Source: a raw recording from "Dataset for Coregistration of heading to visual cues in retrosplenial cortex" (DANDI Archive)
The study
The authors image calcium activity in mouse retrosplenial cortex, in local neurons or in incoming axons, and ask how this region aligns the sense of heading with visual landmarks. An awake, head-fixed mouse walks with the floor of an air-floated circular chamber with visual cues on its wall; a motor turns the chamber, changing heading relative to the cues while the head stays still.

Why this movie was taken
It is one of many recordings, from a session where wall cues were swapped between recordings; nobody chose it for what it shows. Female mouse SKKS090 expresses GCaMP6s in excitatory neurons (Slc17a7-Cre; brighter when a neuron fires). One two-photon fluorescence panel, cell bodies and neuropil, 2.18 µm per pixel (about 830 µm across). 180 frames, 0.3 s apart, 0 to 53.7 s, each averaging 3 raw frames; pixels binned 2x2, lightly smoothed, fixed contrast, no motion or bleaching correction. Brief events are blurred. Chamber still 0 to 3.8 s at heading 135°, then turning at about 21°/s from 3.9 s to the end; full turns completed at 21.2 and 38.4 s. Whether lights were on, and which cues were present, is not recorded.

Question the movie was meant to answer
How does the activity of individual neurons behave while the chamber is still and while it turns, and does it relate to heading across repeated turns?

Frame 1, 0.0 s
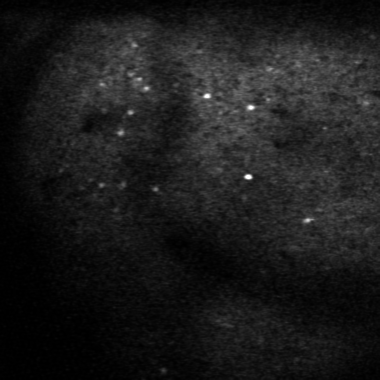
Excitatory neurons of the mouse retrosplenial cortex are being read out through GCaMP6s, which brightens when spikes let calcium into the cell and then fades over about a second or more, so each cell's brightness is a slow, smoothed trace of its recent firing. In other work, this region receives head-direction input from the anterior thalamus along with visual input, and some of its neurons fire over a limited range of headings; combining the two probably helps tie the sense of direction to landmarks. Turning the chamber around the fixed head will change the visual heading without the vestibular signals of a real head turn, so a heading-related cell should brighten at the same angle on each turn.

At this moment the chamber is still at 135°. Only a few compact, soma-sized neurons stand out strongly, with a dozen or so fainter ones, while most of the tissue is a diffuse haze of neuropil and dim or out-of-focus cells. That fits sparse firing, although one frame cannot separate a cell that is firing now from one that is always bright through high indicator content or poor health. The dark bands are probably shadows of surface blood vessels, where silent cells would be hard to detect.

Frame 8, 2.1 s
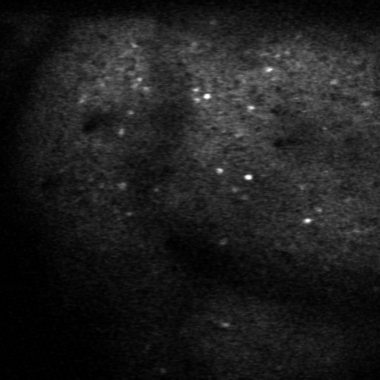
Retrosplenial excitatory neurons are changing their firing while the chamber is still at 135°, so visual heading cannot be driving this turnover. The cells do not switch together. One below the bright vessel-side neuron has lit up by 1.2 s and a second, above it, is clear only by 2.1 s. Another, up and left of the brightest soma, climbs gradually from almost nothing, as expected if calcium builds up over repeated spikes. A neuron in the upper right of the tissue also brightens by 1.2 s and stays up. Meanwhile the neuron to the right of the vessel-side cell dims, and several on the far side of the dark band fade, probably as calcium clears after firing slows.

Staggered, opposite changes in neighbouring cells argue against one common brightness change, though a slight focus shift could contribute. Walking, arousal or internal state may be the source; none is shown here. The brightest soma stays bright throughout, so it is either firing steadily or high in baseline fluorescence.

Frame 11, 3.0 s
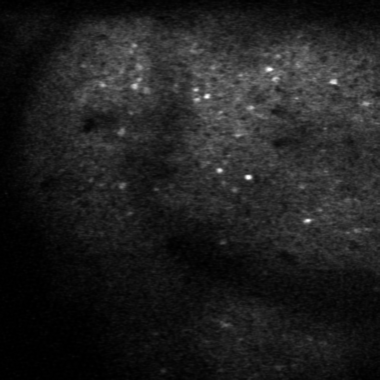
Retrosplenial neurons keep changing their activity with the chamber still at 135°, so a fixed visual heading does not hold these cells at a fixed level. A neuron to the right of the upper-right bright cell is faint until 2.4 s, jumps by 2.7 s and stays bright, probably after a short burst of spikes. Just below that upper-right cell, a neighbour becomes clear only at 3.0 s. The neuron to the right of the vessel-side group instead fades over several frames, as expected if firing has slowed and calcium is clearing. Across the dark band, one cell of a close pair brightens while its partner dims.

The brightest soma and the two small vessel-side cells hold nearly steady, which makes a large focus shift less likely. These changes are a warning for the turns ahead: one brightening at one angle would not show heading tuning. It would need to recur near that angle on later turns.

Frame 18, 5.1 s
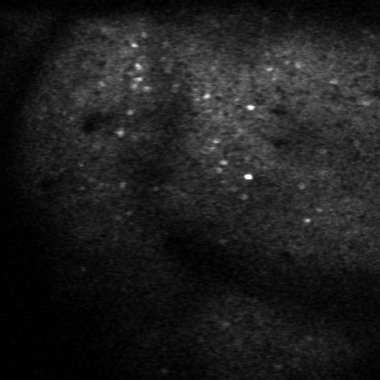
Retrosplenial activity is passing from one set of neurons to another as the chamber starts to turn, although part of the handover begins before any movement. Across the dark band, an upper neuron in the column climbs from 3.0 s, with the chamber still, and peaks at 3.9–4.2 s. Better candidates for the turn itself are two small neurons above the brightest soma, nearly silent until 3.6 s and up by 3.9–4.5 s, and the upper member of a close pair up and left of that soma, which emerges at 4.8 s. The neuron to the right of the vessel-side group jumps by 4.5 s, within about 15° of movement, fitting a burst of spikes. However, it only regains the brightness it had at 0 s, so turning is not needed to drive it.

Others decline, probably as calcium clears: the bright vessel-side neuron loses over a third of its signal between 1.5 and 4.2 s, its two small neighbours fade from about 3.3 s, and the upper-right cells fade mostly after 4.2 s. The staggered timing makes a single focus jump unlikely, though onset could shift the tissue slightly.

Changing visual heading, the start of motion or startle could each recruit these cells. Heading-related ones should return soon after 21.2 and 38.4 s, when the chamber passes these angles without a new start.

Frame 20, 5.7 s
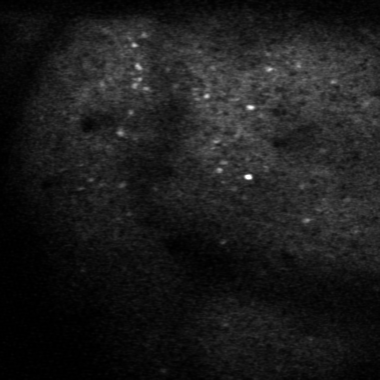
Many of the retrosplenial neurons recruited as the turn began are losing signal by about 38° of rotation, but part of this is probably tissue movement. The two neurons farther above the brightest soma fade from 5.1 s, as does the cell below it, while the brightest soma itself stays bright. In the close pair just up and left of that soma, the upper cell dims and the lower one brightens, mostly between 5.4 and 5.7 s. Opposite changes in neighbours fit firing passing from one cell to the other.

Caution is needed: many cells and the neuropil dim together at 5.4 s without recovering, and a vessel shadow on the right changes shape by 5.7 s, so a small focus shift is likely. A clear drop within 0.3 s is also fast for GCaMP6s clearance. The lower cell is the neuron that built up while the chamber was still. It was brighter at 2.7 s than now, so its small rise near 38° is a bump on a longer decline and not good evidence for heading-related firing.

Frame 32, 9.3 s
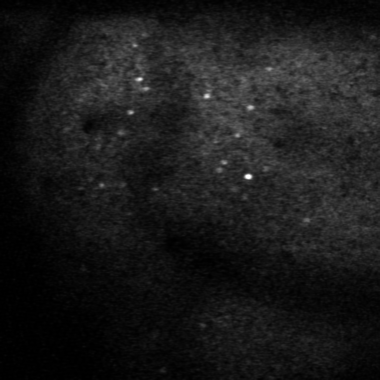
Retrosplenial activity keeps moving through different neurons as the chamber turns from about 38° to 113° past its start. The clearest new response is in a neuron between the close pair and the second-brightest soma at 5.7 s: it is barely visible until 7.5 s, jumps at 7.8–8.4 s, then loses over half of that rise by 9.3 s without disappearing. This fits a burst of spikes followed by calcium clearance, with some firing perhaps continuing. The tissue moves by about 2 µm at 7.8 s, so movement of the animal may have accompanied the onset. Across the dark band, one cell in the column brightens by 8.1 s as the cell just above it fades.

In the close pair, the lower cell falls by 6.3 s while the upper one rises until about 7.5 s, then declines slowly. The second-brightest soma fades gradually. A neuron below and right of the brightest soma, one of the strongest at 0 s, has now lost about two-thirds of its signal, as expected if it fired mainly before the turn. The brightest soma remains high, suggesting no narrow heading preference so far.

This sequence could reflect heading, or simply time since motion began. The new responses should return near 25 and 42 s if heading drives them.

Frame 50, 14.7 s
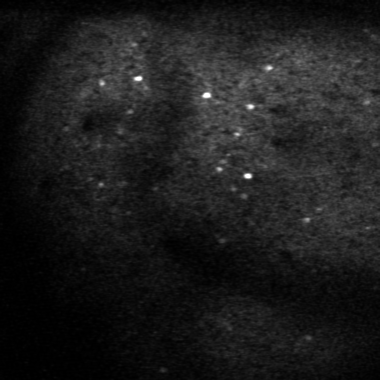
Retrosplenial neurons now include some with sustained activity, as the chamber goes from about 113° to 227° past its start. The neuron beside the dark band, above and left of the close pair, jumps at 9.9 s and stays bright to 14.7 s, probably through repeated firing, since a single burst would have largely cleared. This band-side cell is the bright vessel-side neuron of the still period, so it is returning and not newly recruited. The upper pair cell jumps in the same frame, as the tissue briefly shifts by about 3 µm, so movement of the animal may have contributed to both.

Across the band, one column cell climbs to near the band-side cell's brightness by 12.6 s, a neuron left of the column strengthens by 11.1 s, and two lower cells fade gradually. The cell first active near 8 s flares again at 12.0–12.3 s, so its response was not a single brief burst. The second-brightest soma jumps at 14.7 s.

In the close pair, the upper cell fades from its 9.9 s peak and the lower one brightens between 13.2 and 14.4 s. The lower cell was also bright while still, which weakens its case for a single preferred heading. The brightest soma stays high throughout, still showing no narrow tuning.

The sustained cells could follow a broad range of headings or a slow change in arousal. Heading-driven onsets should recur near 27–28 and 45 s.

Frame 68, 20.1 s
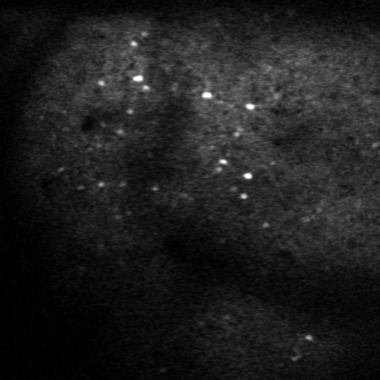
Retrosplenial neurons shift into a new pattern as the chamber nears the end of its first turn, from about 227° to 337° past its start. The upper cell of the close pair is dim until 17.4 s, jumps at 17.7 s and is still strong at 20.1 s, while its partner weakens. The neuron first active near 8 s peaks in the same frame, before fading, as the tissue shifts by about 3 µm; both outlast the shift, which fits real firing around a movement of the animal. The second-brightest soma dims from 17.4 s, then jumps by 20.1 s. The upper-right cell is high until 17.7 s and then fades, fitting calcium clearance.

From about 19.5 s, activity rises across the field: roughly a quarter of the measurable neurons brighten by 20.1 s, with the neuropil. They include the cell below the brightest soma and the topmost cell of the column across the dark band. A common drive such as arousal or movement is probable, with focus a possible contributor.

The topmost column cell was also brighter early in the first turn, but the cell below the brightest soma was only weakly active then, so evidence for heading tuning is slight. The second-brightest soma and the upper pair cell have been active at other angles too. The brightest soma and the sustained band-side cell stay high.

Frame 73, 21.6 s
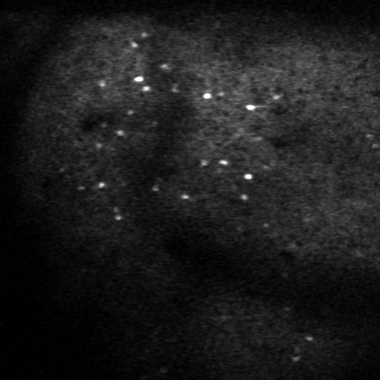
Retrosplenial neurons recruit a new set as the chamber completes its first turn, ending about 8° past the starting heading. Below and left of the close pair, a neuron silent until 19.8 s brightens steadily through 21.3 s, fitting calcium build-up over repeated spikes. Other cells appear mostly between 20.7 and 21.0 s, including one just left of the pair and one right of the second-brightest soma, while the pair's lower cell fades and the neuron below the brightest soma dips. Several neurons across the dark band brighten in the same second.

So many changes in about a second suggest a shared drive to the population. The tissue shifts by about 2 µm at 20.7–21.0 s, so a focus change may add to some of them, but the pattern of vessel shadows and dark gaps is otherwise kept, which argues against a large change of plane. A thin process, probably a dendrite, also becomes visible beside the second-brightest soma from 20.4 s, either filling with calcium or entering the plane.

In the column, the lower cell strengthens by 21.0 s as its top one weakens. Only the first of these cells' angles has been revisited, so this cannot yet separate heading from a burst of network activity. The brightest soma stays high.

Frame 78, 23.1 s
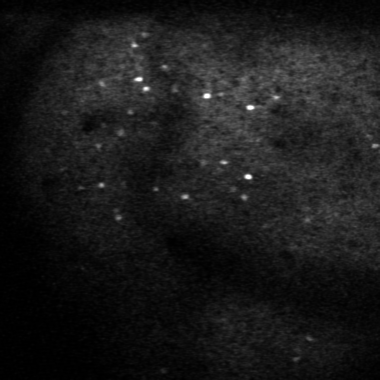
Retrosplenial activity is mostly subsiding as the chamber turns from about 8° to 40° past its start on the second lap. Just left of the close pair, the neuron that appeared before the turn ended fades, as does the pair's upper cell. Across the dark band, one of the lower cells declines over several frames to about half by 23.1 s. Gradual loss fits calcium clearing after firing slows, though many cells dim together, so a small focus change may add to it. The process beside the second-brightest soma is barely visible by 23.1 s while its soma stays bright.

At the far right edge, a neuron brightens by 22.5 s and stays up as its upper neighbour fades, which suggests cell-specific firing.

The pair's lower cell is at its faintest through these angles, whereas on the first turn it was still lit from its activity before the turn. Its level at a given angle therefore depends on recent history as well as any effect of heading. The brightest soma and the sustained band-side cell remain high, still without narrow tuning.

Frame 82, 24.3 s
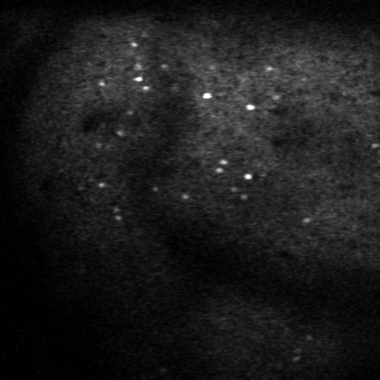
Some retrosplenial neurons switch on as others quieten while the chamber turns from about 40° to 65° past its start on the second lap. In the close pair, the lower cell is nearly invisible at 23.1 s, faint at 23.4 s and clear by 24.0 s, fitting calcium building up over repeated spikes. Its partner dips and partly recovers.

The lower cell also brightened while the chamber was still and again near 190° on the first lap, so its onset here does not point to one preferred heading.

Above and right of the second-brightest soma, the upper-right neuron of the still period re-emerges at 24.0 s and persists, as does the upper cell of the column across the dark band. Because they appear together after a brief dimming of many weaker cells, a focus shift may contribute. Meanwhile the neuron right of the second-brightest soma declines, probably as calcium clears. The brightest soma remains high.

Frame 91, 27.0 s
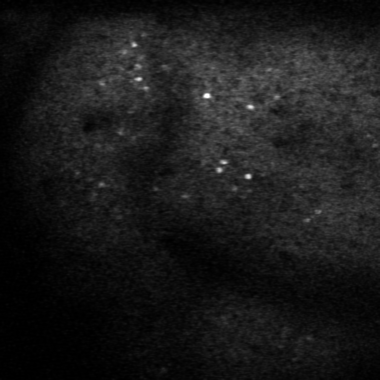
Retrosplenial activity mostly declines as the chamber turns from about 65° to 121° past its start on the second lap. The upper-right neuron falls back by 25.2 s. The cell below the brightest soma is nearly gone by 25.5 s, and the second-brightest soma weakens gradually, fitting slower firing and calcium clearance. Several neurons across the dark band also fade, and even the brightest soma dims somewhat at 27.0 s; such a shared drop could include a small focus shift.

One clear recruitment opposes this trend: a neuron below and right of the brightest soma, beside the dimmer cell that was strong at 0 s, appears at 25.5 s, holds for about a second and dips at 27.0 s with many others.

The neuron between the close pair and the second-brightest soma, which became active near 88° on the first lap and stayed active for most of that lap, remains silent around 25.4 s. This argues against reliable heading tuning in that cell, although a focus change could hide it. Both pair cells and the sustained band-side cell remain active.

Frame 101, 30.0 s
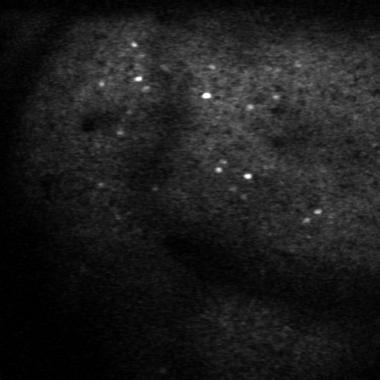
Retrosplenial neurons move further apart in activity as the chamber turns from about 121° to 184° past its start on the second lap. In the close pair, the upper cell declines gradually while the lower one stays up, fitting slower firing and calcium clearance in one neuron only. The upper cell also declined after about 130° on the first lap, so this partial repeat is compatible with heading tuning. The lower cell's first-lap rise near 190° cannot be tested by onset, because it is already active.

The neuron below and right of the brightest soma rebounds by 27.6 s to its highest level so far and remains clear, as expected from repeated firing. The second-brightest soma weakens, while the brightest stays high. The sustained band-side cell was already bright, so its first-lap jump near 130° has no matching onset. A neuron just above it has been building slowly since about 27.3 s and is clear at 30.0 s. These mixed directions favour cell-specific firing over a common focus shift.

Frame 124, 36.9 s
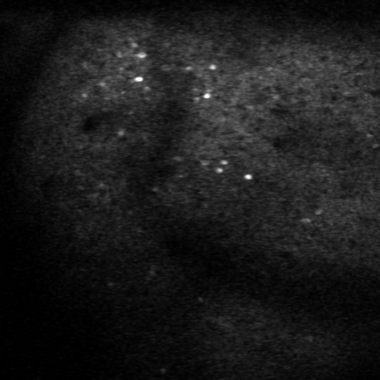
Some retrosplenial neurons repeat first-lap changes as the chamber turns from about 184° to 329° past its start, the best support for heading-related firing so far. In the close pair, the upper cell is faint until 34.2 s, jumps at 34.8 s and stays strong, while the lower cell peaks at 31.5–32.4 s and then weakens. A similar handover occurred near 280–300° on the first lap. The upper-right neuron, right of the one above the band-side cell, is up from about 31.5 to 36 s, near 220–300°; it was also high at 215–290° on lap one. If heading drives it, it should return near 49.5 s. Both cells have been active elsewhere, so any tuning is broad or multi-peaked. The upper pair cell's jumps on both laps also coincide with tissue displacements of about 2–3 µm, so movement could have triggered both.

The neuron above the band-side cell persists, and the upper of its two small left neighbours from the still period returns by 32.4 s. Another cell near the dark band appears then without a first-lap match. A cell left of the pair reappears by 36.9 s, about 20° earlier than before. The second-brightest soma continues fading. The brightest soma dips at 32.4–34.5 s and recovers with the 34.8 s displacement, so focus may explain part of that dip. Across the band, the column's top cell fades as the one below brightens late.

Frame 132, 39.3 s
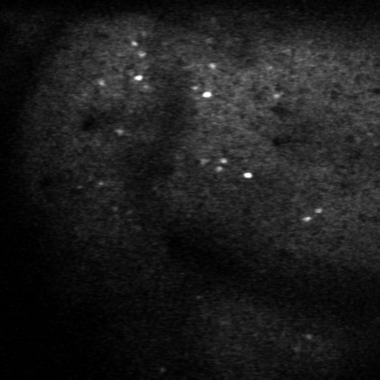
Several retrosplenial neurons gain activity as the chamber completes its second turn, from about 329° to 19° past the start, but the pattern only partly matches the first. The sustained band-side cell, the brightest soma and the upper pair cell all strengthen in the same frame at 37.5 s, as the tissue shifts by about 3 µm. The first two stay high after the tissue returns, so movement-related firing is possible, with some focus change. The upper of the two small cells left of the band-side cell strengthens again from 38.4 s. The two cells below and right of the brightest soma strengthen by 39.0–39.3 s, probably through added spikes.

The cell just left of the close pair stays visible, again active near the turn's end, which is compatible with broad heading tuning. The neuron below and left of the pair, which built up at this angle before, does not return. Nor does the field-wide rise seen at the end of the first turn. Across the dark band, a column cell that was silent at that time is at its brightest near 37.8 s, then weakens. Both pair cells remain lit, whereas the lower one faded then. Heading alone therefore does not explain these cells; arousal or movement could contribute.

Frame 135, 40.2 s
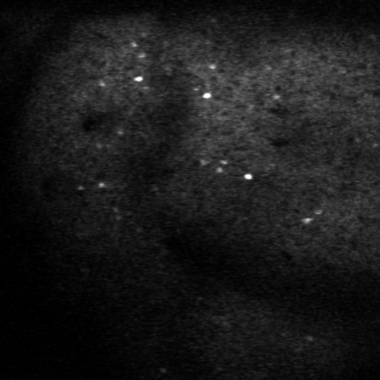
Retrosplenial neurons quieten selectively as the chamber turns from about 19° to 38° past its start on the third lap. In the close pair, the upper cell dims stepwise from 39.6 s while the lower one weakens less. The upper cell was also losing signal at this angle on lap two, but on lap one it was rising overall apart from a brief dip, so this is not a consistent repeat. The lower cell is already lit, so there is no onset to compare.

Across the dark band, the column's second cell and a neuron farther below fade, probably as calcium clears, while a neuron lower still brightens from 39.3 s and its small left neighbour becomes clearer. The brightest soma and the sustained band-side cell stay high.

The whole tissue shifts by a few micrometres, and the upper-right of the two cells below and right of the brightest soma dims into a faint ring, as expected if the plane now cuts past its GCaMP-poor nucleus. Some of the fading may therefore be a focus change, though the opposite changes favour cell-specific firing.

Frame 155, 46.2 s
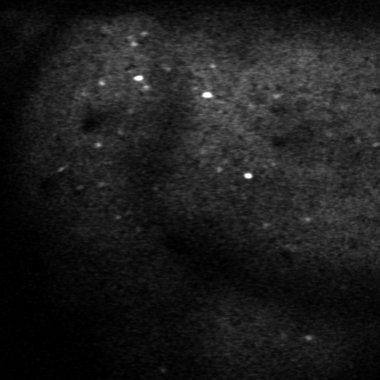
Retrosplenial neurons that were active at the start of this lap mostly fall quiet as the chamber turns from about 38° to 164°. In the close pair, the upper cell is lost between 42.3 and 44.1 s and the lower one outlasts it, then weakens by 46.2 s. The two cells below and right of the brightest soma also fade, fitting slower firing and calcium clearance, though lasting focus drift could contribute.

This weakens the heading account of the pair: the upper cell disappears near 100°, whereas it was strong until about 130° on both earlier laps. The neuron that became active near 88° on the first lap also stays silent, for a second time.

The neuron above the sustained band-side cell peaks at 41.1 s, stays active with fluctuations until about 45 s, then drops by half. The neuron at the far right edge has a separate bout at 42–44 s. Across the band, a thin process-like structure lights up by 42.3 s. From 45.0 s the tissue sits about 3 µm off its usual position, and from 45.6 s cells near the top of the column and beside its bright lower cell begin to rise together, probably with movement or arousal. The brightest soma and band-side cell stay high.

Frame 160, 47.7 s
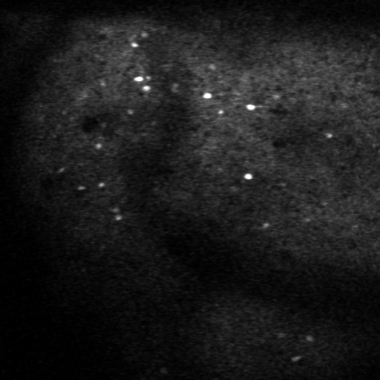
Retrosplenial neurons abruptly recruit a new set as the chamber turns from about 164° to 195° past its start on the third lap. The second-brightest soma of earlier laps, quiet since the mid-30s, appears at 46.8 s and is very bright by 47.1 s, and by 47.4 s its thin process, probably a dendrite, shows again, fitting strong repeated firing. It was weakening at this angle on lap two, which argues against narrow heading tuning.

A small neighbour below and left of it and a neuron farther right follow from 46.8–47.1 s. Across the dark band, several lower cells brighten from 46.8–47.1 s, and the cell beside the column's bright lower cell strengthens by 47.4 s. The close pair does not visibly recover.

Many of these cells were also recruited together near 20–21 s. Of 15 neurons rising sharply around 46.8 s, nine also rose near 20.4 s, where about three would be expected by chance. The headings differ by about 170°, so this ensemble follows something other than heading, probably movement or arousal, which are not recorded. The tissue was displaced by about 3 µm until 47.1 s, so a shared focus change could add to the match, although the dark gaps and vessel shadows do not jump. The brightest soma and band-side cell stay high.

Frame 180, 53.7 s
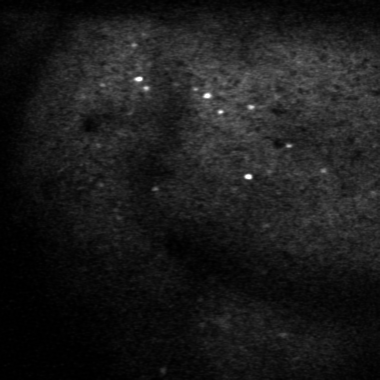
Many of the retrosplenial neurons recruited together near 195° fall quiet as the chamber turns to about 320° on the third lap, while a few others take over. The second-brightest soma fades gradually and its process is mostly lost from 49.5 s. The neuron farther right and several lower cells across the dark band decline over several frames, fitting calcium clearance after a shared bout of firing. Others from the same bout keep firing: the small neighbour below and left of the second-brightest soma grows until about 50.7 s and stays bright, and the cell beside the column's bright lower cell holds until about 51.6 s.

New activity also appears. A neuron beside a dark spot to the right builds up from 50.1 to 53.7 s, and one below and right of it rises from 49.5 s. The small cell left of the band-side cell returns at 50–51 s, near 240–260°, close to its return near 220–235° on lap two, though it was silent there on lap one. Some focus drift could contribute.

The close pair shows no clear return near 280–300°, where its handover occurred twice, nor does the upper-right neuron expected near 49.5 s. These failures weaken the heading account: over three turns, partial repeats occur, but no cell shows reliable narrow tuning. The brightest soma stays high, while the band-side cell dips near 49.8–50.4 s and recovers.

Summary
Retrosplenial excitatory neurons fire sparsely and in shifting combinations, and GCaMP6s reports this as quick rises followed by slower fading as calcium clears. In other work, this region combines head-direction and visual input. Here the head was fixed, so turning the chamber changed heading relative to the cues without real head rotation. Neurons already brightened and dimmed independently while the chamber was still (0–3.8 s), so changing heading was not needed. From 3.9 s, new cells joined as others faded, including one active from about 8 to 22 s and then silent, and a vessel-side cell that returned at 9.9 s and stayed bright. About a quarter of the measurable neurons rose together near 19.5–21 s, around the end of turn one. Many of the same cells rose together again at 45.6–47.4 s, at a heading about 170° away, but not at the end of turn two. Opposite changes in neighbours point to cell-specific firing. Tissue shifts of 2–3 µm accompanied several jumps, so movement of the animal, focus, or both contributed.

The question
This movie answers partly. Individual neurons clearly differ and change during both stillness and turning, but a link to heading is not established. The best support is two partial repeats. The close pair's upper cell took over from the lower near 280–300° past the start on laps one (17.7 s) and two (34.8 s), and the upper-right neuron was high near 220–290° on both. Neither returned on lap three (48–53 s), and both takeover jumps coincided with tissue displacement. Of 98 neurons with clear signal changes, none kept a similar heading profile across all three laps, and about one would be expected to by chance. In other work, about 12% of retrosplenial units in freely moving mice were head-direction cells (PMC10932540). Two full turns and one incomplete turn, slow indicator decay and possible focus drift cannot exclude broad or weak tuning. Unknown lighting and cues limit interpretation further.

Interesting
1. Two neighbouring neurons sometimes handed over activity (5.4–5.7, 13–20, 32–36 s). They could have different inputs or compete through local inhibition. Confidence is low: over the whole recording they were not anticorrelated, and several of the upper cell's largest jumps came with tissue displacement. Motion-corrected traces over many turns, then silencing one cell optogenetically, would test this.

2. One ensemble was recruited twice: of 15 neurons rising sharply near 46.8 s, nine had also risen near 20.4 s, against about three by chance, and the same probable dendrite appeared both times. This could be a brain-state or locomotor event, independent of heading. I am fairly sure of the overlap but unsure of its cause, since the tissue was displaced around both events. Pupil and running records, plus a calcium-independent red marker, would separate firing from focus.

3. The brightest soma stayed high with only modest dips, and the vessel-side (band-side) cell was bright at the start, faded by about 4 s and stayed bright after about 10 s. Both reach the top of the display range in most frames, so their fluctuations are partly hidden. The vessel-side cell's fall and return suggest real activity; the brightest soma could be tonically active or have high indicator levels. Targeted electrical recording would measure their spiking; checking for nuclear GCaMP filling would assess overexpression.

